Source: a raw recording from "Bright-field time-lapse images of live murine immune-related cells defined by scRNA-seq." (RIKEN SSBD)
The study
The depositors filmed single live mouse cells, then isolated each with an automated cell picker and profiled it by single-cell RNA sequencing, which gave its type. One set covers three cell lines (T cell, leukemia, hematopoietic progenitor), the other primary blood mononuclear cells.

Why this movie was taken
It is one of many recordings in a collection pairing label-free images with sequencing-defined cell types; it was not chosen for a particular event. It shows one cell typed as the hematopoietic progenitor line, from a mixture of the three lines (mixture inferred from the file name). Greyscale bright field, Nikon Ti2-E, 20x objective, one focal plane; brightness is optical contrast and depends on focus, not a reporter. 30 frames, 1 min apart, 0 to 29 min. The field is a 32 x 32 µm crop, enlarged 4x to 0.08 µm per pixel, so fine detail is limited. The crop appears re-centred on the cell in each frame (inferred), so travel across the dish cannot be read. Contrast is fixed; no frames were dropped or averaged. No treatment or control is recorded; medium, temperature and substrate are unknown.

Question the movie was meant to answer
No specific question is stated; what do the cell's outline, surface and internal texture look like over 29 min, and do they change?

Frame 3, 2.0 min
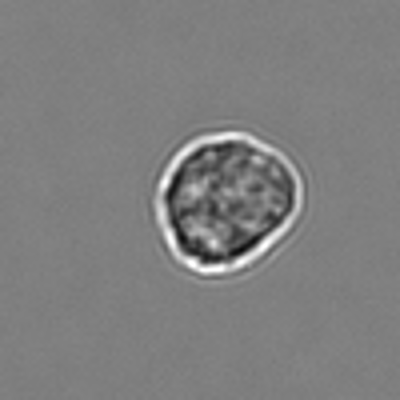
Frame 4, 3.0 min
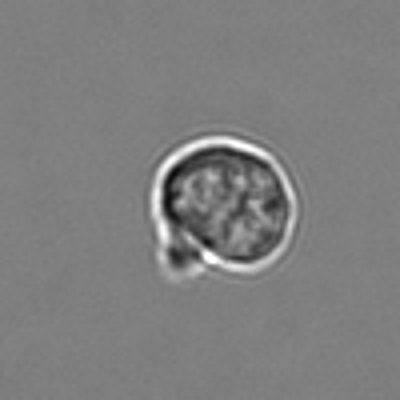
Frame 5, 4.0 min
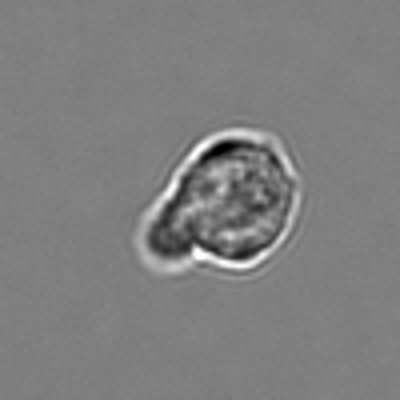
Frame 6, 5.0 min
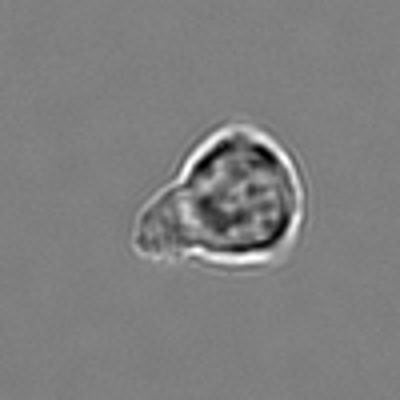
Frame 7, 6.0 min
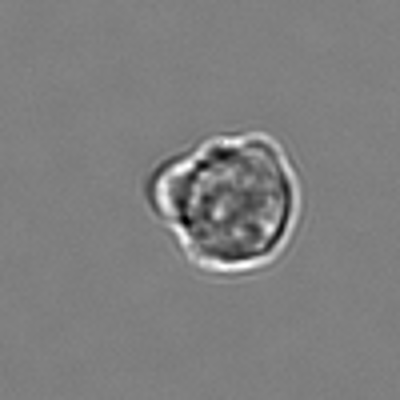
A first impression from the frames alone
The large lobes return to one flank, even after the cell has rounded fully. Seen: the shallow protrusion at 1 min, the lobes at 3-9 min, the corner at 11 min and the new lobe at 15-19 min all arise from the same half of the outline, although the cell is nearly round with a closed margin at 14 min. From 20-22 and 25-27 min the main site is the top instead. Inference: 'no lasting front' may be too strong. The cell may keep a weak cortical site or hidden polarity for about 15-20 min, or respond to an outside cue such as flow, a gradient or a contact, and then lose or turn it. This also limits how much in-plane tumbling occurred. Only about two or three independent episodes support it, and small activity at 12-13 min was elsewhere, so chance is a real alternative.

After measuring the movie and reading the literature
Cell's bulges mostly face left, perhaps by chance
One blood progenitor cell pushed out most of its bulges on its left side for about 18 minutes, but one of the largest was on the opposite side, and with so few bouts the return to the left after rounding cannot be told from chance.

The test that would decide the question, a rotation or cortical marker in many cells, cannot be run here. The tests that could be run do not support a return beyond chance, but they are weak.

The cell is a rounded blood progenitor about 11 um across that repeatedly pushes out lobes and withdraws them. The first reader saw the lobes return to one side after the cell rounded, and suggested a hidden cortical site or an outside cue.

The left bias is real in this one cell. In 14 of 15 lobed frames at 1-19 min the largest lobe is on the left half, and most are under all 15 threshold settings. No lobe is detected at 13-14 min, and the margin is closed at 14 min. This is a single rounding, and one return to the same half has an even chance.

Two things were left out. At 10 min the largest lobe is on the opposite flank, as big as most others (14.1 um2). And the site shifts, from lower left (215 deg at 11 min) to left and upper left (171-141 deg at 16-19 min); mean outlines before and after do not match (r = -0.04).

Giving each bout a random direction reproduces the alignment in 7-44% of trials for the full movie, depending on thresholds, and in 11-12% for the chosen interval. At the 2 um2 threshold 0 of 4 gaps are crossed within 60 deg. Against this, 3 of 5 are at 4 um2, and lobe directions keep a mean cosine of 0.31-0.50 at 7-15 min. A loose memory with 60 deg scatter would be missed 70% of the time.

Other progenitors show no same-side bias (0 of 2 lobing movies). 9_37 holds a side for minutes and then moves around the outline, but never lost its lobes, so it cannot test a return after rounding. 11_90 scarcely keeps a site for a minute; 2 of its 5 gaps fall within 60 deg, about as expected. A leukemia cell does keep a pole at the bottom, and outline correlation detects it (0.35 at 5 min against -0.07 here).

Re-centring cannot turn a lobe and frames are unique, but crop rotation is unrecorded and cell turning could not be measured. The angles therefore do not limit tumbling, as the first reader inferred they might. One-minute sampling may also miss lobes.

The ordinary reading is lobing without a lasting front, as described for unpolarised blebbing zebrafish progenitors (PMC4328143). Weak memory remains possible, at roughly one in six. The record says nothing on it.

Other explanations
1. Weak cortical memory or hidden polarity, about 18%. FOR: 14 of 15 on one half; 44-88 deg change across 11/12-16 min; low power to exclude it. AGAINST: opposite lobe at 10 min; uncorrelated outlines before and after rounding; no same-side bias in 2 other lobing progenitors. The deciding test (cortical or rotation marker, many cells) cannot be run here.

2. Outside cue (flow, gradient, neighbour), about 7%. FOR: side fixed in the image frame for about 18 min. AGAINST: direction later 291, then 88-44 deg; no touching neighbour in the crop; a faint out-of-focus ring enters only at 16 min (supplied frames), after the new bout began at 15 min. The three progenitor movies are from different plates, so their lack of a common direction is not a test; neighbours of this cell are not in the crop.

3. Stable pole on a cell that also turns or rolls, about 7%. Rotation could not be measured; nothing positive supports it.

4. Image processing, about 3%. Crop rotation is unrecorded and untested; frames are unique and lobes evolve smoothly at 3-9 and 16-19 min.

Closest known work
Nearest: PMC4328143 (passages opened). Blebbing in unpolarised zebrafish progenitors is treated as random spatial contractility fluctuations, with lasting polarity only above a contractility threshold; some cells in suspension. Same: lobing progenitors without a lasting axis. Differs: zebrafish, reporters, and no return-angle test in the passages read.

PMC5010735 (passages opened): zebrafish mesendoderm progenitors alternate runs with bleb-rich tumbles; angle between successive runs 56 +/- 34 deg. Same: partial carry-over across a bleb-rich phase. Differs: migration directions in embryos.

PMC9337749 (review, passages opened): bleb position set by cortex gaps, linkers, contractility or curvature; cells can polarise without outside cues.

PMC2808253 (passages opened): T cells without microtubules bleb and form no stable uropod, yet uropod proteins stay clustered. Shows hidden polarity is possible; drug-treated human line.

PMC5532237 (abstract only): Dictyostelium bleb sites predicted from cell geometry.

Left as new: only per-minute lobe angles for one mouse progenitor line cell, without a supported effect. Directional memory in neutrophil-like cells is a recalled lead; searches 26 and 32 did not retrieve it.

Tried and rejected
- Dominant-lobe angle alone as a persistence measure: misses the leukemia cell's bottom pole because its top protrusions outrank it (R 0.22); whole-outline correlation finds it.
- T cell movie as a persistent-lobe control: its steady 198 deg signal is mostly an adjacent out-of-focus particle; valid only for the angle readout.
- Texture matching for rotation: synthetic control worked, real frames decorrelate.
- Frame-independent rotation test (p = 0.0085): frames within a bout are not independent.
- Angular random walk with assumed lag-1 cosine 0.5-0.8: return within 60 deg after 5 min in 35-52% of runs; a model, not a fit.
- In the earlier draft three of the five 4 um2 gaps were quoted; all five are now given. 9_37 is no longer counted as a failed return after rounding, because it had no lobe-free gap at that setting.

